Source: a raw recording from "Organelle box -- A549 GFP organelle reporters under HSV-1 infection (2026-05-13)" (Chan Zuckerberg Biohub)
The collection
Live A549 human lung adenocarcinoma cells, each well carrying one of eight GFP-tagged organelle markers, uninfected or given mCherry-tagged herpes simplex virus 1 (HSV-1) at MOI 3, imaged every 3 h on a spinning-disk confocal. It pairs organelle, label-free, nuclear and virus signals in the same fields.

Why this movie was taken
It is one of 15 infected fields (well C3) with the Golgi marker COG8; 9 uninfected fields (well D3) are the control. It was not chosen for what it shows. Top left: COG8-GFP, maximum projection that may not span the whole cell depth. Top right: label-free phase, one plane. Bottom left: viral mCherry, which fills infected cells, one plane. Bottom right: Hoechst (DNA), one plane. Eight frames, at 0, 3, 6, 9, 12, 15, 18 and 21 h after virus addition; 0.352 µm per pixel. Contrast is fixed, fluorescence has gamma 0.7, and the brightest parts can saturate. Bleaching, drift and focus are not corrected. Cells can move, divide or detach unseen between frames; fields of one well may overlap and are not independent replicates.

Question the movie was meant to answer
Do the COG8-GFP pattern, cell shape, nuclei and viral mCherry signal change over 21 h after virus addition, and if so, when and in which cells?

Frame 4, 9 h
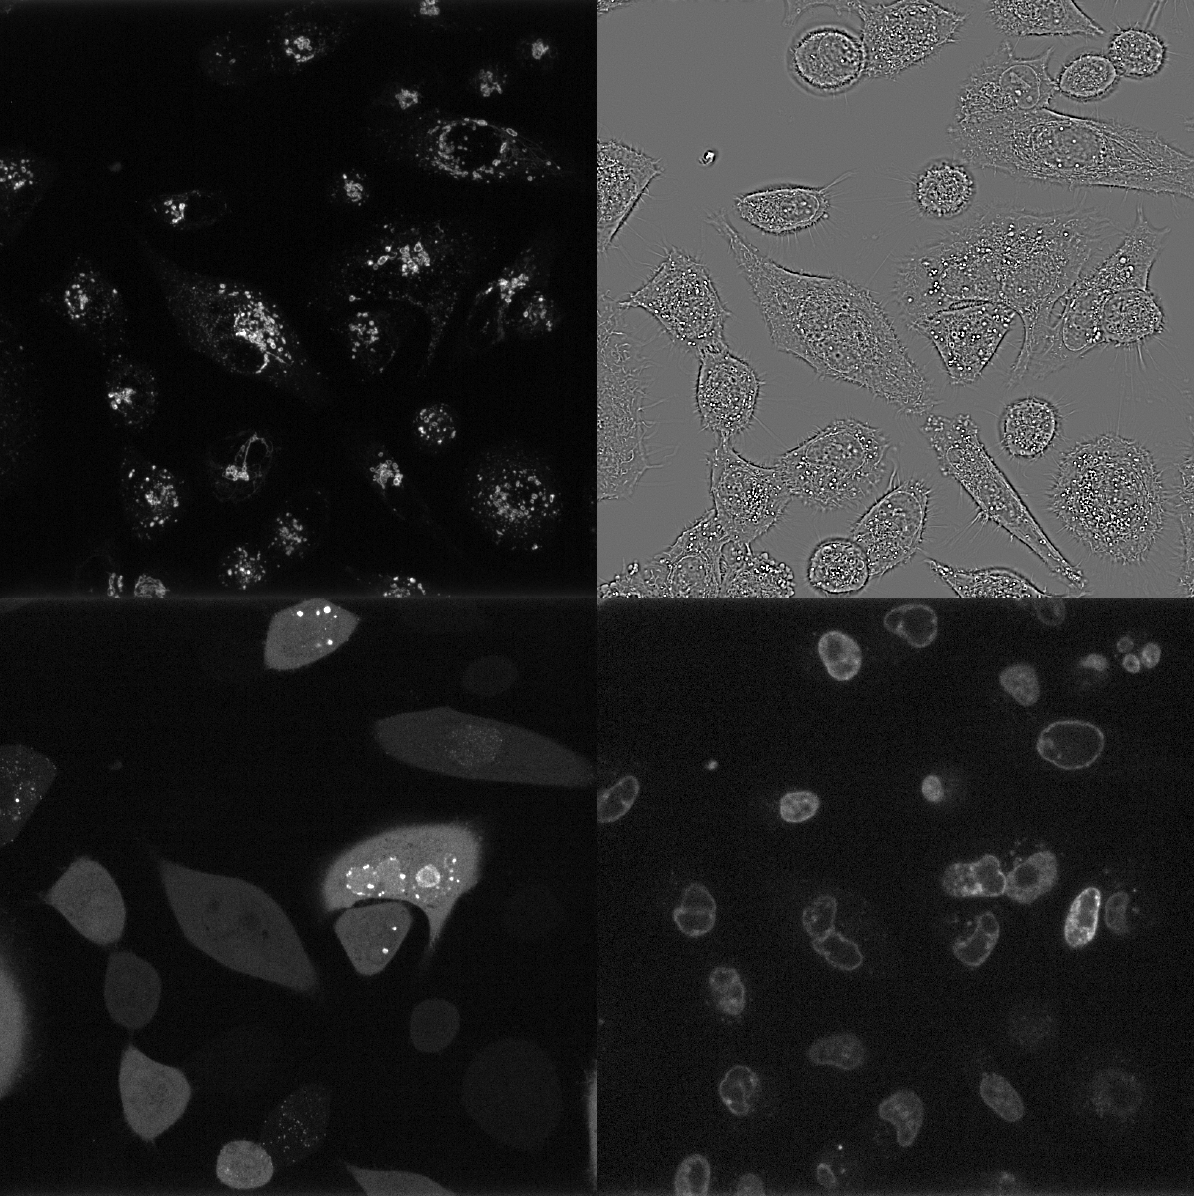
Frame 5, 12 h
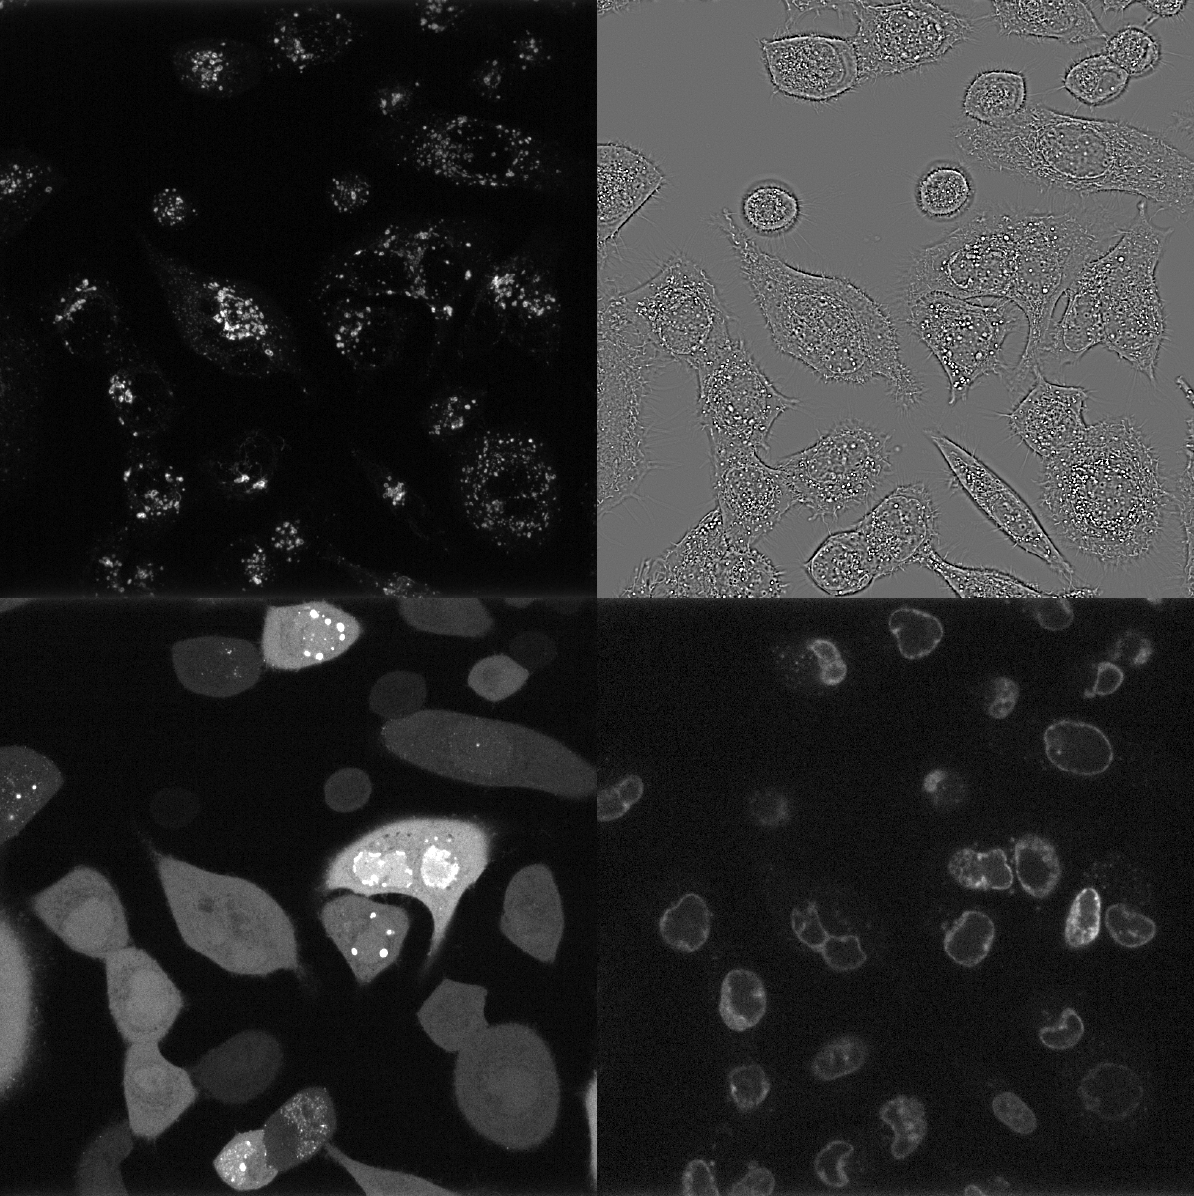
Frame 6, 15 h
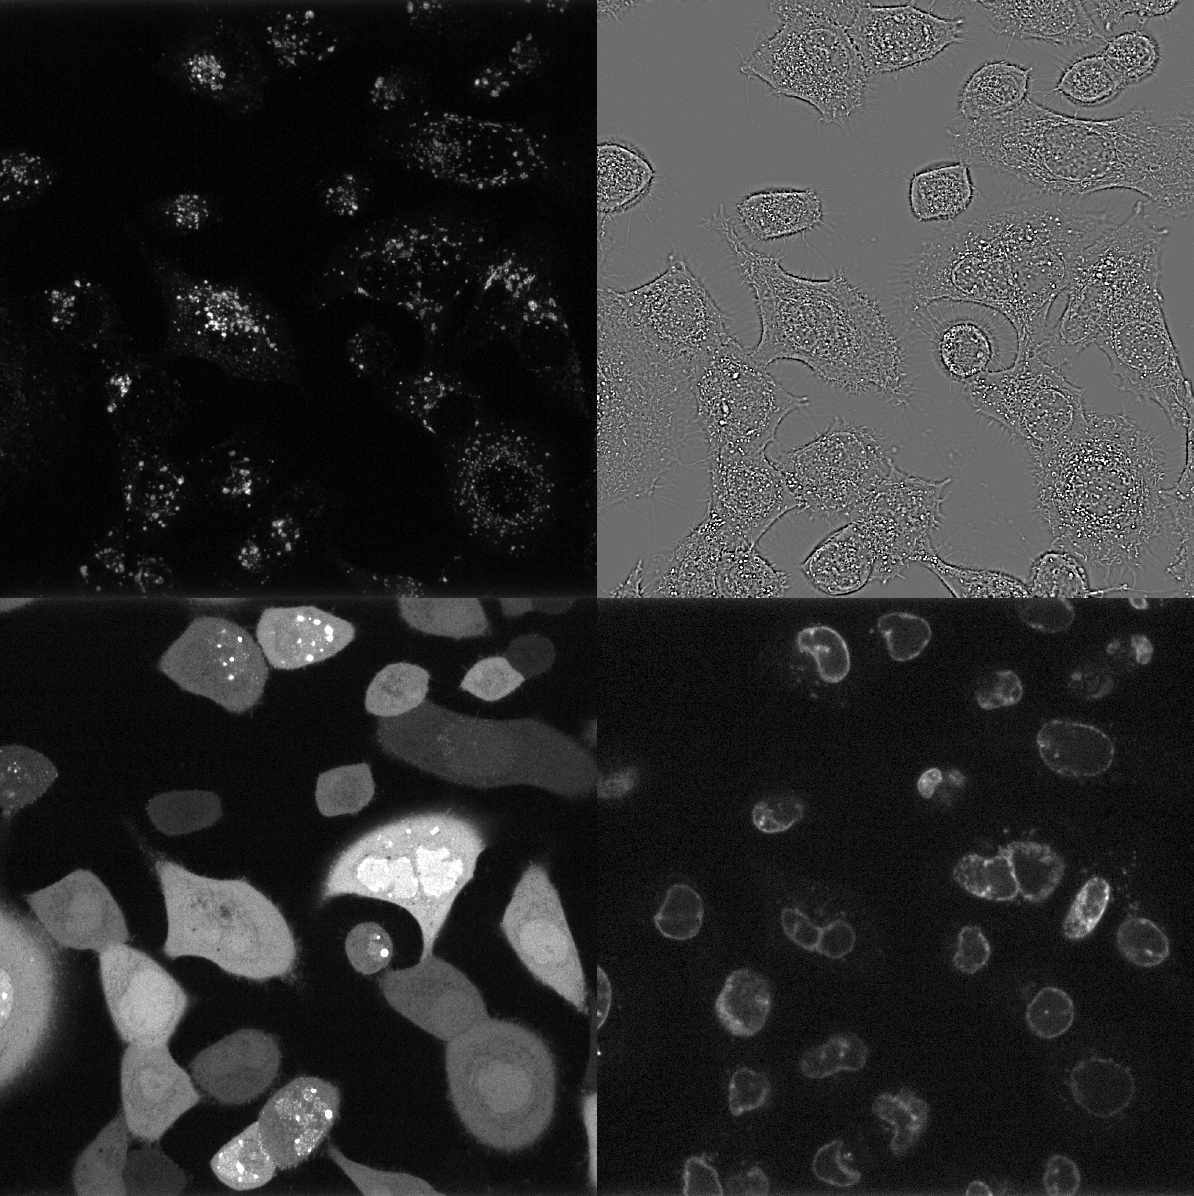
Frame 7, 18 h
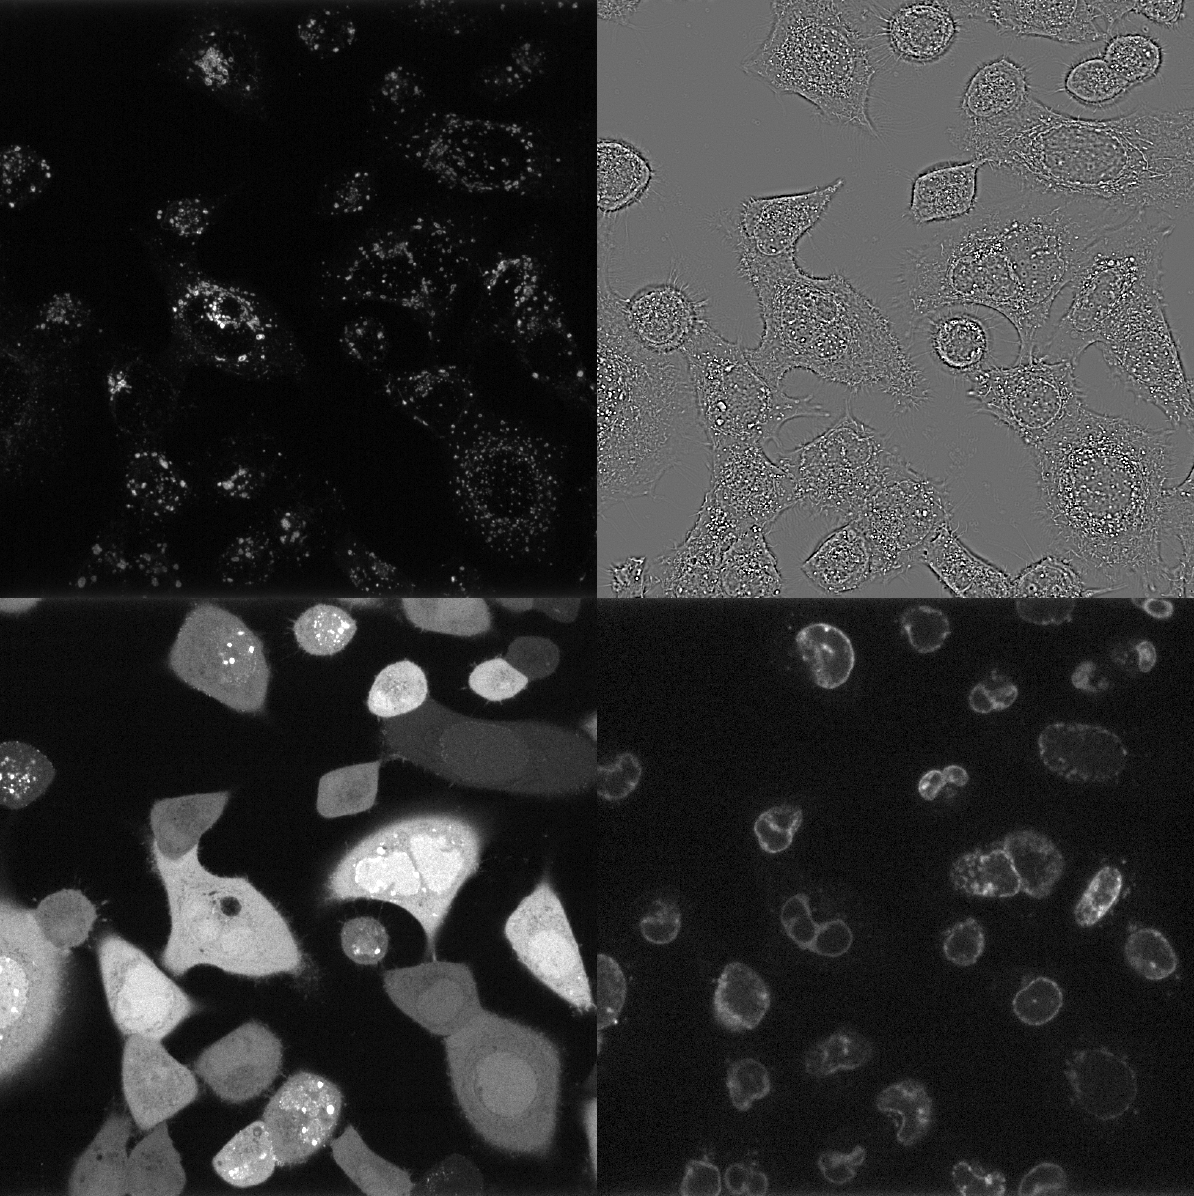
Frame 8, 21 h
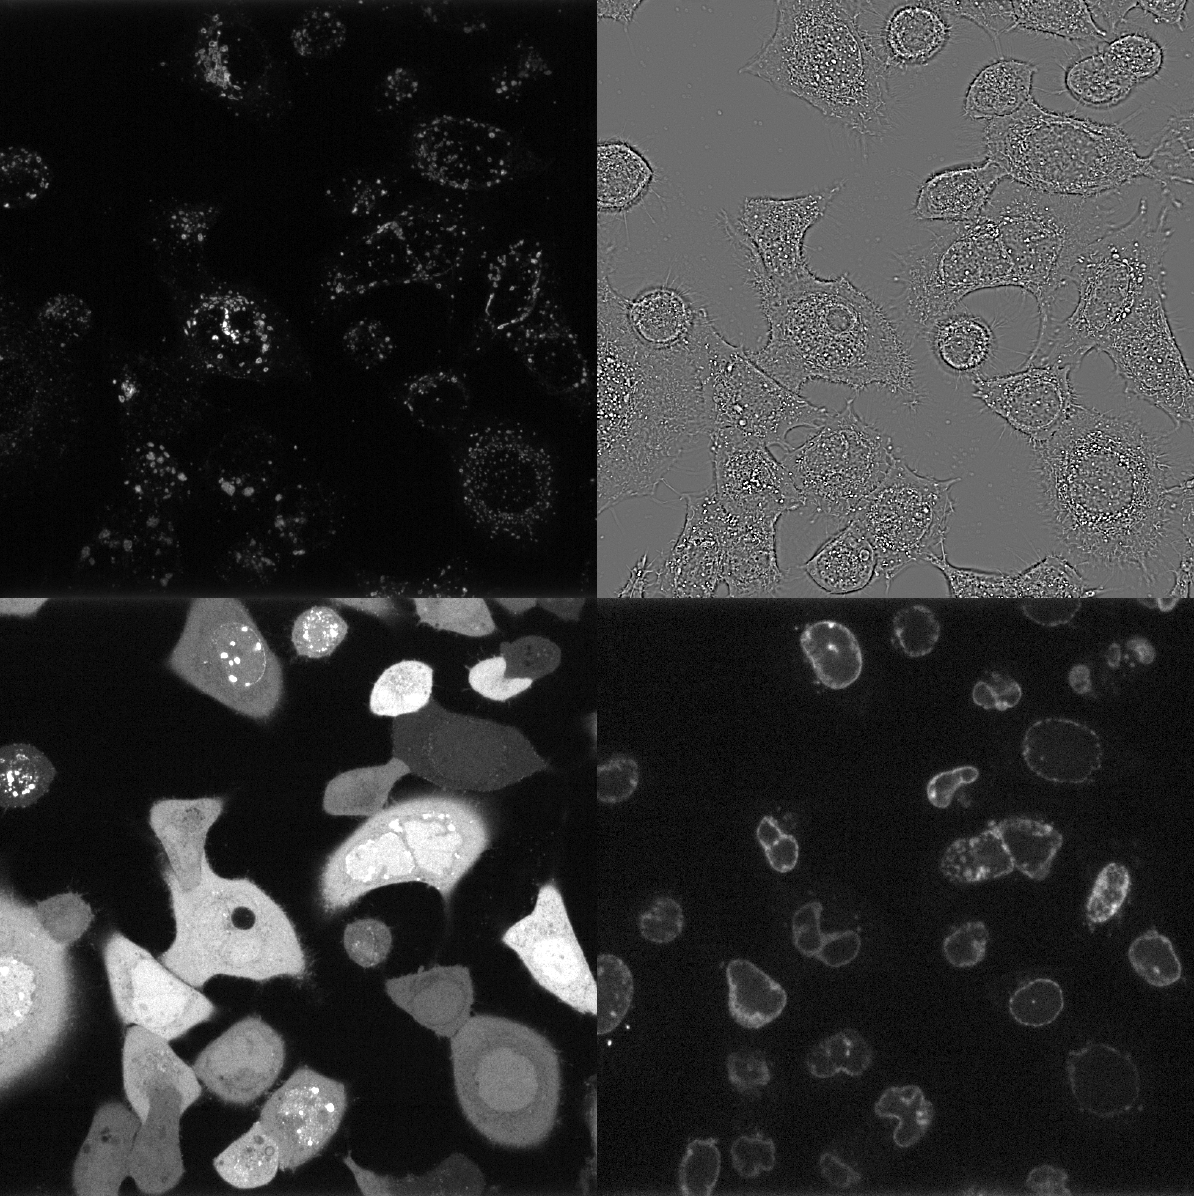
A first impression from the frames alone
The Golgi disperses in a cell with no clear viral reporter and with chromatin still bright and textured. Seen: this cell's compact COG8 becomes globules by 12 h and strands along the nucleus by 21 h. Its nucleus stays brighter and more textured than the rimmed nuclei around it, and no clear mCherry outline of its own appears. An infected cell overlaps it at 9-12 h. Established: uninfected control fields keep mostly compact Golgi outside mitosis. Inference: it may be abortively infected with early viral proteins but no reporter, responding to signals or contact from the syncytium-like neighbour, or carrying reporter-null virus. If real, Golgi breakup would not need late viral expression within the same cell.

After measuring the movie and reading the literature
One reporter-negative cell still breaks its Golgi
In a virus-treated dish, one lung cell never visibly lit up with the virus's red reporter over 21 hours, yet a clearing opened in its nuclear DNA stain and its Golgi later scattered, so "no red" may not mean "no virus"; whether virus was inside was not tested.

Not tested: whether virus was in this cell. No antigen or genome stain exists, and this is one cell in four infected fields (0 of 3 others repeat it strictly).

What is seen holds up. A spindle-shaped cell between a bright, probably fused cell and an infected neighbour shows no mCherry outline to 21 h. Its excess over distance-matched background is about one linear unit, near autofluorescence in uninfected nuclei (0.6-0.9), against medians of 46-103 in positive nuclei. It is the lowest of 81 nuclei scored at 21 h, and in a scan that included most of the edge the only COG8 area at background mCherry.

Its Golgi breaks up, but later than a score can confirm at 12 h. Granular globules are visible at 12-15 h, yet the largest piece still holds 0.94 of COG8 area at 12 h, falling to 0.50 at 18 h and 0.21 at 21 h. My 9 h count was contaminated by the neighbour and is discarded.

The nucleus changes first. It was already brightest at 3 h, so brightness says little. Between 6 and 9 h a chromatin-poor area opened, from 3-6% to 34-40% of the nucleus, and stayed. CV rose to 0.32-0.34, the reporter-positive value, above the 99th percentile (0.31) of controls. HSV-1 replication compartments displace chromatin this way (PMC6832731).

I infer infection with reporter missing, silenced or below detection (65%). Against it: in other reporter-negative cells high CV was not tied to broken Golgi (2 of 14 v 5 of 24 compact at 9 h). Bystander response (18%) is weakened by the nuclear change and by the lack of a distance effect, a small test. An ordinary late infection takes 10%.

The first reader's wider claim, that break-up needs no late viral expression, is not supported: mCherry's kinetic class is unknown, and in 43 tracked cells break-up came before the reporter in 7, in the same frame in 21 and after in 15. Of 14 reporter-negative cells scored broken at 9 h, 10 later turned red.

COG8 is a maximum projection, which can merge neighbours (it did at 9 h); mCherry and Hoechst are single planes. These could shift timing, but not easily create five frames of nuclear clearing or the 18-21 h dispersal.

Nearest paper opened: PMC5572415, Golgi fragmentation only in ICP8-positive neurons. What remains new is one live reporter-negative example, not shown to lack ICP8. Strands at 21 h hint at regrowth, but only 1 of 6 low-reporter cells shared them. Staining for ICP4, ICP8 and viral genomes would decide.

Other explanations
1. Uninfected bystander responding to neighbours, about 18%. FOR: it lies between two bright cells throughout. AGAINST: nuclear clearing; reporter-negative cells with broken and compact Golgi were equally far from positive cells (9 h: 56 v 51 µm, p=0.87, n=14 v 24; 12 h: 35 v 28 µm, p=0.48, n=8 v 9). Small test, blind to soluble signals. UV-inactivated virus or conditioned medium would be needed and cannot be run here.
2. Ordinary but very late or weak infection, about 10%. FOR: excess of about 1 unit at 12-21 h exceeds the cell's own early value. AGAINST: no rise from 15 to 21 h (5.2, 4.9, 4.5).
3. Scattered COG8 belongs to the overlapping neighbour: under 3% at 18-21 h, where outlines separate. True for part of the signal at 9 h.
4. Focus, bleaching, glare, mitosis or death: about 4%. Hoechst and mCherry are single planes and could miss or mimic features, but the nuclear clearing persists for five frames and the neighbour's mCherry is sharp.

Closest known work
Nearest: PMC5572415 (opened in passages). HSV-1 fragments the Golgi in >60% of infected neurons at 8 hpi, and only in ICP8-positive neurons, read as needing productive infection. Same: fragmentation. Differs: fixed neurons, viral antigen not a reporter. What is left as new here: one live, reporter-negative cell with nuclear clearing and later Golgi dispersal, not shown to be ICP8-negative, so no conflict is shown.
PMC7948757 (opened in passages): two-colour HSV-1; Golgi compacts in stages 1-3 and is fragmented in all 12 stage-4 cells; cells without viral protein are counted non-infected.
PMC6570482 (opened in passages): ICP4-YFP-negative cells mostly carry some viral transcripts and are called abortive. No Golgi result in passages read.
PMC5676043 (opened in passages): only some cells start reporter expression, linked to cell cycle.
PMC6832731 (opened in passages): replication compartments displace chromatin and nuclei enlarge.
PMC2882321 (opened in passages): ICP0 dismantles microtubules from the early phase; a possible route, not a Golgi result.
Abstracts only: PMC5138200, PMC6992570.

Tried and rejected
Start of Golgi break-up at 9 h: dropped after a check showed neighbour globules in the 9 h count; at 12 h the masked score is still one cluster. Golgi and nucleus changing in the same interval: dropped for the same reason. Nuclear clearing shrinking after 12 h: not upheld by the tighter mask (38% at 12 h, 34% at 21 h). Broken Golgi and high nuclear CV linked in reporter-negative cells: p=0.004 at 6 h (n=8 v 72) but p=0.52 and 0.48 at 9 and 12 h. Distance effect: none. Golgi before reporter in general: 7 before, 21 same frame, 15 after, of 43 tracked cells. mCherry puncta (5-6 at 18-21 h): mostly off COG8, not used. The fragmentation score checks-23% of controls broken at 0-3 h, so only 9 h onward was compared. Links of 22-25 px may swap cells. A script line failed in a check and was rerun in a check.

